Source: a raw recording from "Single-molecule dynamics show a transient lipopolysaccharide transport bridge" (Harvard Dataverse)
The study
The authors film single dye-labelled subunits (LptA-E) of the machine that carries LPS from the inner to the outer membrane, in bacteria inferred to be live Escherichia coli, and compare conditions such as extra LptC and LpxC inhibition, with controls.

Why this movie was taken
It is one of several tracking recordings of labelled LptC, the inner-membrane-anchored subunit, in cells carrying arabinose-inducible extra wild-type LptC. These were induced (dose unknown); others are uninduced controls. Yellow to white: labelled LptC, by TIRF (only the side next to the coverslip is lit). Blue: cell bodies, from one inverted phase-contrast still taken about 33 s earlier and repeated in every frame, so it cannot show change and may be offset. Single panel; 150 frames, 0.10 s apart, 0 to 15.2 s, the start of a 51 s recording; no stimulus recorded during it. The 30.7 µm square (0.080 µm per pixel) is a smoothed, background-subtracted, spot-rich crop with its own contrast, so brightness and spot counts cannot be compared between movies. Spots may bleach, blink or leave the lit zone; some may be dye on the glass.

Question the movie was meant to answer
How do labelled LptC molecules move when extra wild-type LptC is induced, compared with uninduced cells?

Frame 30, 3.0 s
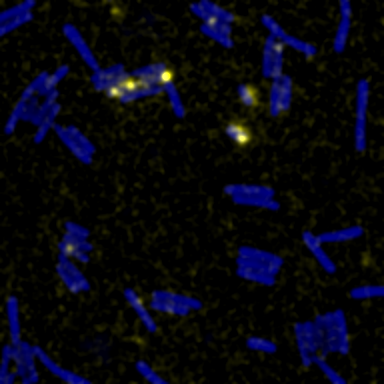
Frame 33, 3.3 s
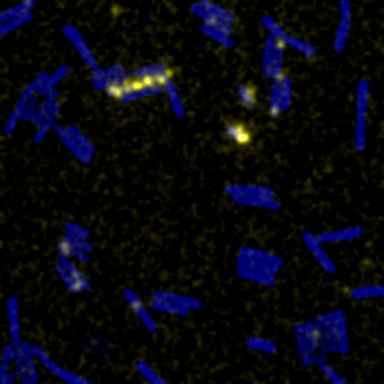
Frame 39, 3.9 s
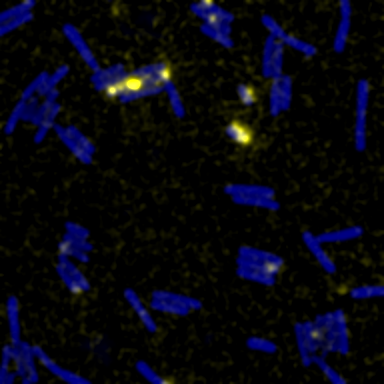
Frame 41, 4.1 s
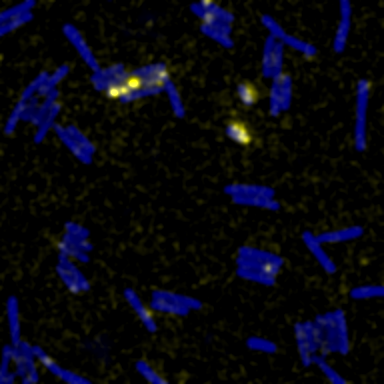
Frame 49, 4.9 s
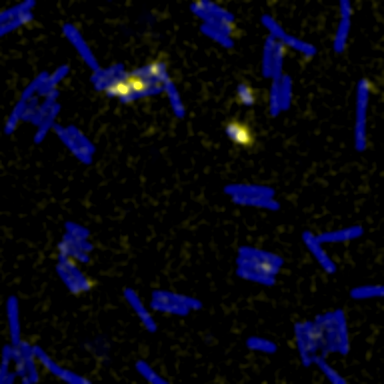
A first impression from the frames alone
LptC signal disperses and then re-condenses at the same spot in the LptC-rich cell. Seen: a compact patch forms, breaks up and re-forms at nearly one position. By eye its centre at 5.9-6.0, 9.0, 11.6-12.6 and 14.3-15.2 s agrees within roughly 0.2 µm, although signal spread along the cell in between (6.4, 8.2, 13.3-14.1 s). Notes 17 and 18 first favoured a held cluster, then chance overlap. Chance overlap explains the dispersal but not the return to one place. Inference: LptC may exchange rapidly through a fixed site, such as a group of Lpt bridges, a forming septum or a membrane fold. The site would persist while the molecules turn over. Plainer causes are that mid-cell lies closest to the glass, or that two cell ends overlap there.

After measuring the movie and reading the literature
Recurring bright LptC patch, cause not settled
In one unusually bright rod, label for the LPS-transport protein LptC brightens and fades near one place, but that place lies beside a likely junction between two cells, similar places occur in other cells, and these movies cannot tell a binding site from crowding plus cell geometry.

Two tests that would decide this cannot be run: a uniform membrane dye, and the full 51 s recording. What follows rests on one rod for 15 s.

LptC is anchored in the inner membrane. One rod carries far more labelled LptC than its neighbours, and the first reader saw a patch in it that breaks up and re-forms, suggesting a fixed site.

The place is real. Average signal peaks at 2.4 µm along the rod, 148 against 75-92 elsewhere, in both halves of the movie. Nine episodes, some only brief flicker, share a centre to 0.07 µm SD. The break-up is partial: the patch keeps at least a third of its mean, and at 8.2 s it was not depleted while the right side brightened.

The setting differs from the description. The phase has a gap at 2.6-3.2 µm, fluorescence dips near 3.1 µm and the two sides are uncorrelated, r = -0.14. I infer two cells end to end, the patch near the inner end of the left one. Some apparent spreading is then the neighbour.

Chance can return signal to one place more often than the reader assumed. Other spots diffuse at about 0.05 µm²/s, and free molecules without fading gave a peak this strong in 15-35% of whole-rod runs. But the joint pattern, strong peak and nine episodes, appears in 0-19% of whole-rod runs and 0-3% for the left cell. Chance alone is thus disfavoured. For the left cell, an assumed 60% local brightness excess reached 2.5-12%, an assumed trap 4% without fading and 44% with. The trap fits best only if molecules fade as I assumed, with rates I chose. Brightness per peak is only slightly raised at the place, which speaks against strong geometry, though saturation and overlap blur it.

Similar stable places appear in 5 of 18 other bright lines, in 3 of 5 other movies, including an uninduced control. The most similar rod, in other2, does not show it. The criteria were set afterwards and stuck dye is possible. So it is not tied to extra LptC.

Smoothing and overlap merge molecules into a patch, saturation flattens it, and the crop was chosen for spots; laser flicker is not the main cause.

The source paper could not be opened. The nearest paper opened, PMC11898776, finds LPS transport over the cylinder and at the division site, with LptD around the periphery. What would be new is a fast LptC site, and that is untested. I score it low.

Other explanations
1. Fixed optical or geometric preference (closest to glass, cell overlap, cell-end shape) plus chance: 55%. FOR: beside the phase gap in a packed group; same place in both halves; similar stable places in 5 of 18 other lines. AGAINST: peak brightness is only slightly higher there (median 178; 165 next door; 153-157 at most other sites), and an assumed 60% excess gives the joint pattern in only 2.5-12% of runs. No uniform dye was imaged.
2. Fixed site with fast LptC exchange (bridge group, septum, fold): 25%. FOR: simulated trap gives the joint pattern in 56% (whole rod) and 44% (left body) with fading. AGAINST: only 6% and 4% without fading; trap size and rates were my choice; similar places occur without induction; no Lpt partner was imaged.
3. Chance overlap of free molecules alone: 20%. FOR: peak strength alone is common without fading. AGAINST: joint pattern 0-19% (whole rod) and 0-3% (left body).
4. Held cluster: under 5%. Patch autocorrelation is 0.35 at 0.3 s and it loses up to two thirds of its signal.
5. Laser or focus flicker: under 5% (r = 0.05-0.08).
6. Forming septum (a form of 2): under 10%. The phase gap and dip are about 0.7 µm from the patch.
Rivals 4-6 are small and overlap the listed shares.

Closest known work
PMC11898776 (opened, passages) is the nearest: LPS transport in E. coli followed with fluorescent wheat germ agglutinin. New LPS appears over the cell cylinder and at the division site, not at old poles; LptD lies around the whole periphery. Same: where this machine acts. Differs: LPS and LptD rather than LptC, much slower, no recurring LptC patch in the passages read. Left as new: only a recurring bright LptC place on a scale of tenths of a second, cause unknown. It cites the source paper (Törk et al. 2023) for bridge formation.
PMC5147803 (opened, passages): TonB and FepA tracked with simulations of curved cells; TonB confined to 0.27 µm radius. Same: diffusion simulated on a rod. Differs: other proteins, no shared site.
PMC6054660 (abstract only): outer-membrane protein islands; other membrane, stable clusters.
PMC10842706 (source): could not be opened.

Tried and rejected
One diffusion rate for everything: the large-scale mode falls to 0.43 at 1 s while patch signal falls to 0.35 at 0.3 s, so fading was added as an assumption, not measured. The first simulation set molecule number from a short noisy run; redone. Oscillation between ends: anticorrelation only -0.14 to -0.2, not pursued. Mid-cell position: rejected on the phase gap. Depleted peak counts near 3.1 µm: may be a filter effect, not used alone. My first draft said no clear repeat; the wider count in a check overturned that. Saturation prevents counting molecules in the patch.

